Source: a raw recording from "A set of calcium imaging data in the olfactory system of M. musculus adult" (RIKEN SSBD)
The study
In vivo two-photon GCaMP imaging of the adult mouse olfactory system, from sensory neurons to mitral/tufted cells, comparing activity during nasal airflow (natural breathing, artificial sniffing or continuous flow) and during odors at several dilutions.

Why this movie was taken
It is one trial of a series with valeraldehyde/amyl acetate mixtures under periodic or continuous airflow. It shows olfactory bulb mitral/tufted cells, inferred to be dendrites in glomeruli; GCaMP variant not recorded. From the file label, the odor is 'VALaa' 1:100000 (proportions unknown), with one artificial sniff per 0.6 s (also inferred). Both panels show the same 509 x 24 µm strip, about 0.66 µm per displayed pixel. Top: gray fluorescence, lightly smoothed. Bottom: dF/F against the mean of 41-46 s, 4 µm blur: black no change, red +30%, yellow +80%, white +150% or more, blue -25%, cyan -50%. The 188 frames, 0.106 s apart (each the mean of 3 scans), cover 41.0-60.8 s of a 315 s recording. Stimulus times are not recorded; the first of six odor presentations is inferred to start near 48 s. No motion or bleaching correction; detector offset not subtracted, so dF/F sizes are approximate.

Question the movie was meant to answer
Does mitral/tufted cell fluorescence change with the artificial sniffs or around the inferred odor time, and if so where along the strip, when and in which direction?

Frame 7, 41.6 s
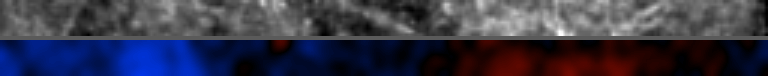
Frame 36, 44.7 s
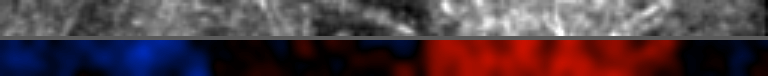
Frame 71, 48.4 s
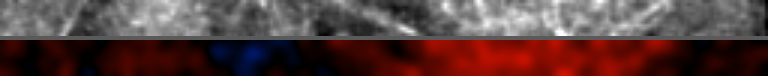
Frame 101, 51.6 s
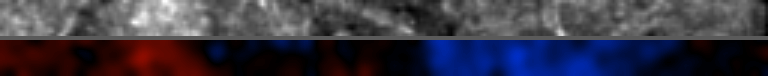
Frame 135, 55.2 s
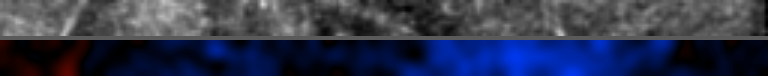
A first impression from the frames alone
A neighbouring unit misses its airflow upswings while the first stretch is excited. Seen: at 48.8 and 49.5 s the first stretch is strongly up and the next one is clearly below its mean, across a sharp border. The notes measure 5-18% below through two expected upswings. Inference: interglomerular inhibition cancels airflow-driven input here. Established: short-axon cells can carry inhibition between glomeruli. The drop is deepest well inside the neighbour (about 80-135 µm), not at the contact line, which suits a whole-glomerulus effect better than blur or a displaced edge.

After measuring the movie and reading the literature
Odor mutes a neighboring glomerulus's response to sniffs
In both pulsed-airflow movies, for the two sniffs in which an odor strongly excites one patch of mouse olfactory bulb output-cell dendrites, the patch beside it loses most of its usual response to each puff of air and then recovers; the cause cannot be told from these movies.

The mechanism could not be tested. No axon imaging, drug or silencing data exist here, A responded in every odor event, and the one informative comparison, continuous airflow, went against simple inhibition of B by A.

What is seen: mitral and tufted dendrites in this strip rise and fall with each artificial sniff. When odor comes, the leftmost unit (A) roughly doubles its fluorescence for two sniffs. In those sniffs the adjacent unit (B) peaks below its own mean, in 4 of 4 odor sniffs across the two periodic-airflow movies, whereas 62 of 62 other sniffs peak at +5% or higher. The two-sniff mean is -24% in both movies, outside every control window. A region chosen only from non-odor frames gives -22% and -23%. The drop fills the unit and ends where its correlated activity ends. Two other sniff-locked units keep normal peaks, so the air pulses did not fail. Shift tests recovered injected displacements in both directions and found almost none in the data. Averaging three scans per frame blurs timing but could not remove two peaks in one unit only.

Corrections to the first reader: at 48.8 s B is only at its normal trough; the deficit runs from about 48.95 to 50.0 s. Upswings are strongly reduced, not absent. The drop is not deepest away from A but roughly even, slightly deeper toward A.

Evidence against: under continuous airflow A rises as much (+102%) but B changes only -4% (z = -1.0), although its fluorescence is no lower. Outside the odor, A and B do not covary negatively. That trial matches the main movie's texture poorly (0.39 against 0.93), so it may sample other tissue.

Inference: inhibition within the bulb is the leading account, because B departs from expectation about 0.1 s after A, one unit is affected, and recovery is quick. Whether A drives it is open: mapped lateral inhibition is sparse and unrelated to distance. Direct odor suppression of B's sensory neurons remains a serious rival. The claim covers one pair of units in two movies, apparently one field of one animal.

Suppressed glomeruli beside excited ones are known; the nearest paper I opened is PMC11908152. What is left is the sniff-by-sniff timing and the tentative contrast between pulsed and continuous flow. The likely source paper and Economo et al. 2016 could not be opened, and either may already show this. I score it as a repeatable new case of a known kind.

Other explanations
1. Odor directly suppresses B's sensory neurons (at the receptor, or presynaptically), about 30%. For: inhibitory odor responses are reported in sensory-axon glomeruli (PMC7335155); one unit is affected. Against: no clear drop to the same labelled odor under continuous flow. Decisive test (axon imaging) cannot be run.

2. Inhibition in the bulb from unimaged odor-activated glomeruli rather than A, about 20% and included in the 55%. For: mapped lateral inhibition is sparse and unrelated to distance (PMC6367436). Cannot be separated from A here.

3. Weaker air pulses during odor delivery, under 3%. Against: the units at 215-275 and 290-430 µm peak at 30, 35% and 52, 53% (main) and 21, 23% and 28, 28% (Conc_2), all within or just above their usual range.

4. Motion, focus, light spread, display or averaging, under 3%. Each frame is the mean of 3 scans (0.106 s), about 5-6 frames per sniff, which blurs timing but cannot remove two successive peaks in one unit only. Spread from A would brighten B. A display artefact is unlikely because gray and color panels agree. The 41-46 s baseline overlaps the odor response in Conc_2, but its peaks were measured from gray values against non-odor frames. A brief focus change confined to B is not formally excluded.

5. Chance, under 1%: 0 of 62 other sniffs are as low.

6. Phase shift rather than loss, about 3%: mean and maximum both fall, and remaining small peaks lie within about one frame of the expected time.

The rest is left to unlisted causes.

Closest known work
Nearest paper opened: PMC11908152 (passages read). Same: two-photon mitral/tufted glomeruli, some excited and some suppressed by one odor, suppression growing with excitation, no consistent clustering. Differs: awake, concentration series, not resolved against an airflow rhythm. What is left as new: the within-sniff timing, the loss of airflow upswings in an adjacent unit, and the contrast with continuous flow, the last from one trial.

- Economo et al. 2016 (PMC6474342; tried, not open): selective inhibition among glomeruli controls mitral/tufted output; citing papers report suppression being prevalent with 2 Hz artificial inhalation. Probably closer than any opened paper and may already contain this; not checked.
- PMC6597857 (passages read): artificial inhalation with GCaMP; suppression rare, its detection dependent on baseline activity. Single cells at 0.25 Hz.
- PMC6367436 (passages read): lateral inhibition from about 5% of glomeruli, unordered in space. Spikes, no airflow test.
- PMC7335155 (passages read): antagonism and inhibitory responses in sensory neurons; basis of rival 1.
- PMC13116878 (passages read): airflow-driven basal activity that permits odor-evoked decreases. Awake, slow sensor.
- PMC3027679 (passages read): continuous nasal flow gives no respiration-related rhythm in rat bulb. No neighboring glomeruli.
- PMC7378796 (passages read): sniff-locking and inhibitory odor responses; no neighbor comparison.

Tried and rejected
- Frames 74-75 as the start: rejected, B is at its ordinary trough.
- Complete loss of upswings: rejected, small ones remain.
- Drop deepest away from A: not supported, slightly deeper toward A.
- Hand-picked region as the cause: rejected, a region chosen from non-odor frames gives -22% and -23%.
- Motion, saturation, repeated frames: rejected.
- Global sniff failure: rejected.
- Floor effect under continuous flow: not evident.
- Averaging all six odor presentations: not possible, only 41.0-60.8 s is available.
- Negative covariation of A and B outside odor: not found.
- Brightening near 140-150 µm after the second odor sniff appeared in all three movies but similar events occur at other times; not claimed.

